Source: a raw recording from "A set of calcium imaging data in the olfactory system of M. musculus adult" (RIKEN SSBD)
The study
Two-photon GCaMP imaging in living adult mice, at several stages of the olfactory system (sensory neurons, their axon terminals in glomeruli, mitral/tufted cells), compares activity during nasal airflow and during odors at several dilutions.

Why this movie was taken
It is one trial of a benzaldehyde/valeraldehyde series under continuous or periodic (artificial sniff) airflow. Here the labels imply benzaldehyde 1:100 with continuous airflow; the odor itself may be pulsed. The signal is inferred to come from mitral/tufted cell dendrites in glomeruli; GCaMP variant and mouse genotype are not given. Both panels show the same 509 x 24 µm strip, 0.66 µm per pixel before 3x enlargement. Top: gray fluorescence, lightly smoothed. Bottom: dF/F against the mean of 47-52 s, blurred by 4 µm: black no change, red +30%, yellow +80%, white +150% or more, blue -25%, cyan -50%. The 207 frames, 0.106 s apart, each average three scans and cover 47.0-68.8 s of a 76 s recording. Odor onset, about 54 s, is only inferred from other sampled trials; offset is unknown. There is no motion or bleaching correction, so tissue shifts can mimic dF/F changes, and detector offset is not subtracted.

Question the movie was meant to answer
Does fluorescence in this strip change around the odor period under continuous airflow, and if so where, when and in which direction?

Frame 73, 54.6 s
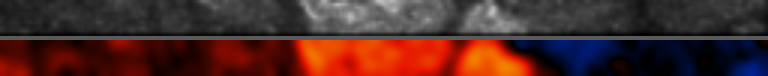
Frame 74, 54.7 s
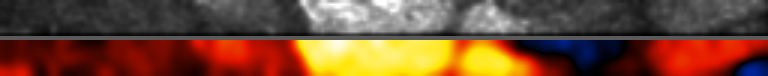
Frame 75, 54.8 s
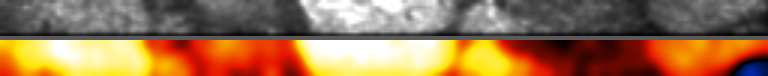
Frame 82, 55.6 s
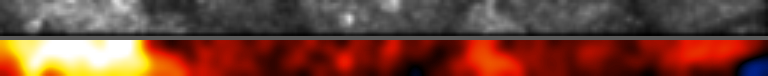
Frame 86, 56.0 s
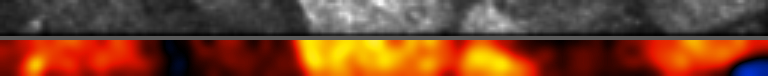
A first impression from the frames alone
Glomeruli split into two phase groups on one 0.61 s beat under airflow labelled continuous, and phase does not follow distance. Seen: from about 56.2 s the end tuft and brightest tuft burst together. The neighbour and far-end tuft peak in their troughs, about 0.2-0.25 s earlier than the next burst, for at least five cycles. The neighbour borders the brightest tuft yet pairs with the distant far-end tuft. No such beat was seen before 54.5 s. Known: mitral/tufted cells can follow odor pulses, and glomeruli differ in input timing. Inference: a pulsed odor is the likely clock, and each glomerulus sets its own phase through receptor input timing or local inhibition. If airflow and odor were truly steady, the bulb would be generating the rhythm itself, which would be more surprising.

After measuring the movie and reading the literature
Smell glomeruli keep different beats in one odor train
In one strip of one mouse's smell centre, two spots light up about a fifth of a second earlier than a third in every beat after the first of a ten-beat odor response, and a different odor changes that order, which points to pulsed odor followed with different delays at each spot rather than to a rhythm made by the brain.

What cannot be tested here comes first. There is no valve, airflow or breathing log, no blank-pulse trial and no recording of input to these tufts. The clock and the cause of the delays are therefore inferred. All six movies appear to show one strip, so the counts below are repeats in one field, not animals.

Seen: under benzaldehyde in airflow labelled continuous, the neighbour and far-end tufts peak about 207 and 251 ms before the end tuft, in 9 of 9 cycles after the first, and again in 9 of 9 cycles of the second continuous movie. Both periodic-airflow movies show the same lead, larger by 60-100 ms. The brightest tuft is less regular. It pairs with the end tuft from about the fifth cycle, in 6 of 9 cycles, after an early first burst and a missed second beat. So the first reader's 'two groups' from about 56 s is roughly right for all four tufts, while the neighbour and far-end tufts separate earlier.

Could processing have made this? Motion correction leaves the lags unchanged, gamma moves them by at most 2 ms, and simulated three-scan averaging preserves true delays; slow decay or long bursts gave at most 123 ms. They could, however, explain the smaller lags of the brightest tuft and part of the valeraldehyde pattern.

Valeraldehyde gives another order in 2 of 2 movies: neighbour and far-end tufts now trail the end tuft by 40-61 ms. Against this contrast, responses are much smaller, the strip has shifted, and before alignment the two halves of the neighbour disagreed in movie 149. I put odor-dependent timing at about 75%.

The clock is very probably external: 0.60 s and ten bursts in the end and neighbour tufts in 6 of 6 movies, matching the airflow beat visible before odor in 2 of 2 periodic movies. A pulsed odor is the simplest reading; valve flow pulses may contribute.

'Phase does not follow distance' is not shown by these four tufts, which run late, late, early, early. The non-monotonic valeraldehyde map supports it better, with the same cautions.

Novelty is low. The nearest paper opened, PMC6597857, reports differing mitral/tufted latencies and odor-specific input timing within a glomerulus; PMC9145232 reports following of odor pulses. The likely source paper, cited in a check, is about phase coding of odor identity, and the label points to its Figure 8 or S8, but I could not open it. What remains is the brightest tuft's missed second beat, 4 of 4 with benzaldehyde, whose cause is untested.

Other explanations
1. Bulb-made rhythm under steady odor: about 3%. For: the 'continuous' label, no valve log. Against: period equals the external airflow beat; 10 bursts in 6 of 6.
2. Motion, averaging, smoothing or gamma: about 2%. Tested directly; none gives 200 ms.
3. Flow pulses from the odor valve add a mechanical part: about 20% as contributor. For: D and F follow airflow before odor in 2 of 2 periodic movies, and their lead is 60-100 ms larger there. Against: valeraldehyde order differs. The needed blank trial is absent.
4. Slow calcium decay or long bursts: about 30% as contributor, mainly to C and to the valeraldehyde lags; cannot alone give the D and F leads for the kinetics tried.
5. Left-right gradient or wave: about 5%. For: benzaldehyde order. Against: valeraldehyde map is not monotonic, about 100, 240, 140, 450, 160 ms along the strip.
6. Light from neighbouring tufts or out-of-focus tissue in weak regions (E; D and F under valeraldehyde): about 25% as contributor, not tested.
7. Two discrete groups as a category: not shown. Four tufts, C joining late, E unsteady.

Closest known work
Nearest paper opened: PMC6597857 (passages). Two-photon GCaMP with artificial inhalation; mitral/tufted cells differ in latency, and sensory input to the same glomerulus can differ in timing between odors. Left over here: steady lags between named neighbouring tufts over a pulse train in airflow labelled continuous.
PMC8059884 (passages): glomerulus-specific glutamate timing on mitral/tufted tufts; successive inhalations adapt, facilitate or suppress. Differs: inhalation-driven, glutamate.
PMC9145232 (passages): mitral/tufted cells couple to 2 and 20 Hz odor pulses with compensated flow. Differs: electrophysiology, natural breathing, no neighbouring glomeruli.
PMC8127944 (passages): most glomeruli follow plume fluctuations. Differs: irregular plumes.
PMC7378796 (passages): sniff-locked activity; cites Iwata for it. Differs: breathing-driven.
Iwata et al. 2017 (not opened): probable source.

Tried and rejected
Motion, region choice and gamma, frame averaging as causes of the D and F leads. Hidden airflow beat in continuous trials (not found; periodic trials as positive control). Monotonic gradient (fails under valeraldehyde). My first statement that all four tufts split from the second pulse: withdrawn for C. My first statement that the missed pulse is specific to benzaldehyde: weakened, since responses differ in size. C's odor-dependent shift: withdrawn, within kinetic effects. First registration script failed. Two searches refused at the limit.

